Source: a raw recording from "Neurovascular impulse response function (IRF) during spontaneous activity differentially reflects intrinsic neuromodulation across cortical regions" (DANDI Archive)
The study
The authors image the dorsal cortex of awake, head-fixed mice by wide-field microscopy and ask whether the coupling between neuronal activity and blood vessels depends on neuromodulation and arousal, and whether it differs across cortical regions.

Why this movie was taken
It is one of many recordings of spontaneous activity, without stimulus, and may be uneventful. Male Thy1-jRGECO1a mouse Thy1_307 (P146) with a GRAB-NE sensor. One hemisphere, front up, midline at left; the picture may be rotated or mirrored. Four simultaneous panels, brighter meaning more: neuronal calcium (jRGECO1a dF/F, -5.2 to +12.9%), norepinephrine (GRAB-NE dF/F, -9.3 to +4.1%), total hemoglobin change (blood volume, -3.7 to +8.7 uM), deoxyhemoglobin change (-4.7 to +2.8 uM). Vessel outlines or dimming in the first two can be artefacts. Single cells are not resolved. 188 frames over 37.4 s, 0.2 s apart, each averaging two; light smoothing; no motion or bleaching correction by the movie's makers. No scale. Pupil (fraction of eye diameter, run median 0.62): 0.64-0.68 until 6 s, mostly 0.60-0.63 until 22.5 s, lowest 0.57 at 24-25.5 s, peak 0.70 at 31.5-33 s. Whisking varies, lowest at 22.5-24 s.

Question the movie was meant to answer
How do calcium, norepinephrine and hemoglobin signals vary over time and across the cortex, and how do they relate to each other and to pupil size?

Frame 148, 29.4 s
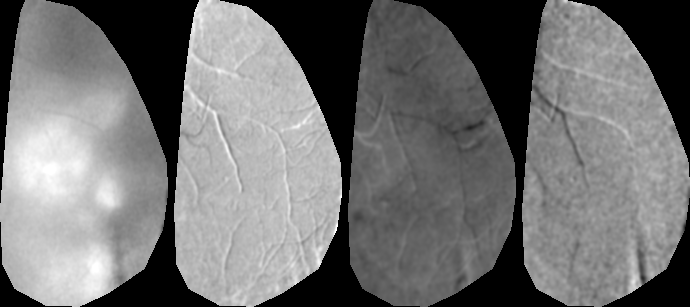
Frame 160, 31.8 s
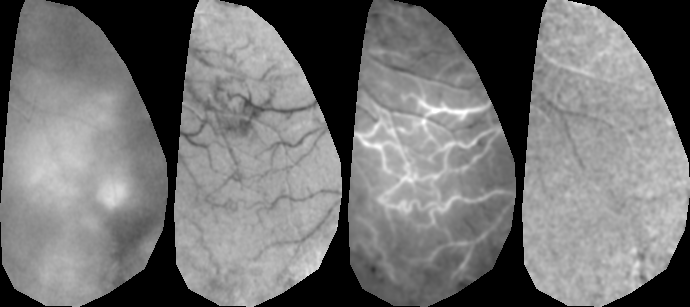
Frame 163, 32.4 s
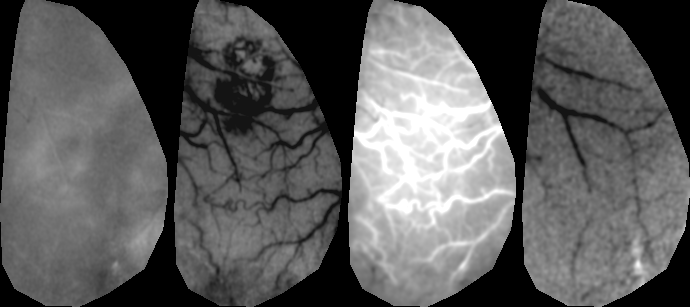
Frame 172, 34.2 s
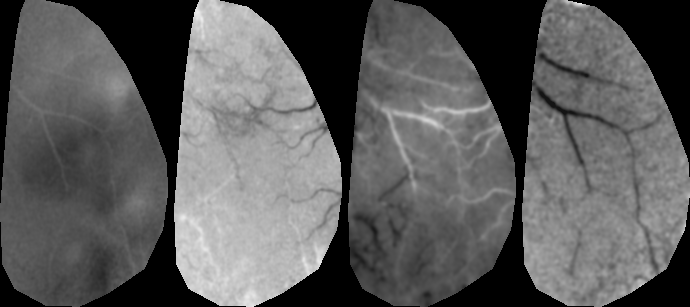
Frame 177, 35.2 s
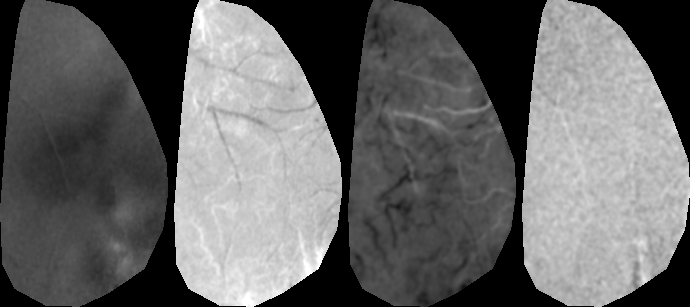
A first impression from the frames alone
Medial and lateral arterial trees fill and empty separately. Seen: at 27.6 s, after a medial-central calcium burst, mainly the branches entering from the midline side and their central junction fill, and at 28.8 s the midline stem is still bright. At 5.2 s and 30.8-32 s branches entering from the lateral edge fill as well, and at 31.8 s a frontolateral branch is among the brightest although calcium is strongest in central and lateral-central cortex. As the surge ends (33-34.2 s) the medial branches empty first and the lateral-edge branches stay filled. Established: midline-side arterioles usually come from the anterior cerebral artery and lateral ones from the middle cerebral artery, joined by anastomoses. Inference: the medial tree follows local firing, while lateral filling needs conducted dilation or a wider arousal or movement drive. This would make regional coupling depend on arterial supply as well as on cortical area. The notes mention a joining network but not this split in timing.

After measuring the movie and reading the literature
Midline vessels swell more than lateral ones
In one awake mouse some short bursts of brain activity swelled the arteries near the midline far more than those nearer the side, but the surrounding tissue showed the same gradual difference, so this looks like a regional difference in blood flow rather than two separately controlled artery trees.

The test this claim most needs, identifying which artery feeds each branch and comparing both sides at equal local calcium, could not be run, and peak display clipping limits the timing. What can be said is narrower than the claim.

In this mouse a burst of medial-central firing near 27 s swells the midline-side arterioles to 0.67-0.79 of their rise in the next surge, and four of five lateral segments to only 0.23-0.37, the fifth to 0.55. Such medial-favoured events (lateral/medial rise below 0.6) make up 7 of 21 in its two recordings, all from one animal. The split at 28 s is unclipped, though it weakens with another baseline.

The lateral branches then fill later, by about 1.2 s on displayed values. If clipping cut the medial peaks by a third, the lead shrinks to 0-0.3 s. In the second recording it is only 0.1-0.3 s. Emptying is not confirmed as separate: displayed half-fall differs by at most about 0.4 s apart from one frontolateral branch, and less clipped tissue falls together on both sides. Clipping could still hide an earlier medial fall of up to 0.8 s. Veins, posteromedial undershoot and the frontolateral branch make up much of what the eye sees.

Trees or territory? Each segment's fill ratio closely matches that of its own surrounding tissue in three events (r 0.93-0.96), and the gradient crosses the joining branches without a step. That favours a regional gradient. Against it, once tissue is regressed out vessels correlate better within a tree than between trees (about 0.56-0.70 against 0.29-0.34); nearby segments would do so anyway.

Local firing explains some of the difference, as lateral calcium is weaker, but not all: calcium scales similarly between bursts while lateral blood volume does not. Models from local calcium predict lateral vessels worse and miss late lateral filling. Yet over all events lateral volume falls short of the calcium ratio in only 12 of 21 and exceeds it in 9, so there is no steady lateral threshold. Conducted dilation, nonlinearity, arousal and norepinephrine remain untested causes.

In mouse Thy1_302 only 3 of 19 events are medial-favoured and the surge empties in the opposite order by 0.17 s; two other movies were not measured for this.

Averaging two frames limits timing to 0.2 s; the clip was drawn from the half of the run where pupil varies most, which favours large surges. The nearest opened paper reports backward-conducted pial dilation; the source record already announces regional and arousal dependence. I rate this an ordinary regional gradient of low interest.

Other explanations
1. State-dependent arousal, movement or norepinephrine effect on lateral cortex, about 15% as main cause. For: pupil is about 0.65 at the first burst and 0.70 in the surge; residual lateral filling above. Untested: one such surge in this clip, and the GRAB-NE panel is contaminated by blood.
2. Separate control by arterial supply, about 10%. For: with flanking tissue regressed out, vessel traces correlate 0.69/0.70 within medial/lateral trees against 0.29 between (second movie 0.56/0.70 against 0.34), and 0.67/0.83 against 0.55 after local calcium. In the 8.8 s event the medial-lateral gap is larger in vessels (0.30) than in tissue (0.20), as slightly for the 28 s burst (0.41 against 0.36). Against: at 13.4 s it is larger in tissue (0.44 against 0.35); no step at joining branches. Neighbouring segments correlate better anyway, and source arteries cannot be identified here, so the decisive test could not be run.
3. Display or processing artefact, about 10%. Clipping can make most of the 1.2 s delay and can mask early medial emptying. It cannot make the 28 s burst split, which is unclipped there and nearly so in the reference window (at most 9% of arteriole pixels clipped). Motion edges remain.

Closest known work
Nearest opened: PMC7481125 (passages), stimulus-evoked dilation running back along pial arteries in awake mice. Same: spread from active tissue to upstream pial arteries. Left as new: spontaneous events, a whole hemisphere, medial against lateral feeders with calcium, seen in one mouse.
PMC6026131 (passages): mouse pial arterioles, leptomeningeal anastomoses and the ACA/MCA watershed; anatomy only.
PMC7758068 (passages): arousal state changes blood volume and coupling, hyperemia conducted over several hundred microns; sleep states, no medial-lateral comparison.
PMC11177117 (passages): a very similar imaging system; nothing on arterial trees in those passages.
PMC6286957 (not opened; abstract opening): gap junctions and pial or penetrating artery dilation in anesthetized rats.

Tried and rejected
My first version said clipping did not matter for timing; a check shows it does, and the delay and emptying statements are narrowed. The 'remaining at 34.2 s' measure in a check favoured lateral vessels because its reference precedes the lateral peak. The L1 dip at 32.4 s coincides with clipping and is not interpreted. Squared-calcium terms helped within the movie (L4 0.39 to 0.71), but across movies trained on the second movie lowered L2, L3 and L5 fits while raising L4 to 0.52. Calcium-to-HbT lag is 2.4-2.8 s laterally here, against about 1 s medially, which favours a slower lateral response; in the second movie L1-L3 lag 0.6 s but L4 and L5 lag 2.8 and 3.4 s, so it is not consistent. The second movie's surge reference is heavily clipped medially (0.55-0.71 of arteriole pixels), which inflates its medial fill ratios; its small-event lateral/medial ratios do not use that reference. In its 13.4 s event lateral tissue falls below baseline. Scripts in checks stopped with errors and were rerun as a check.

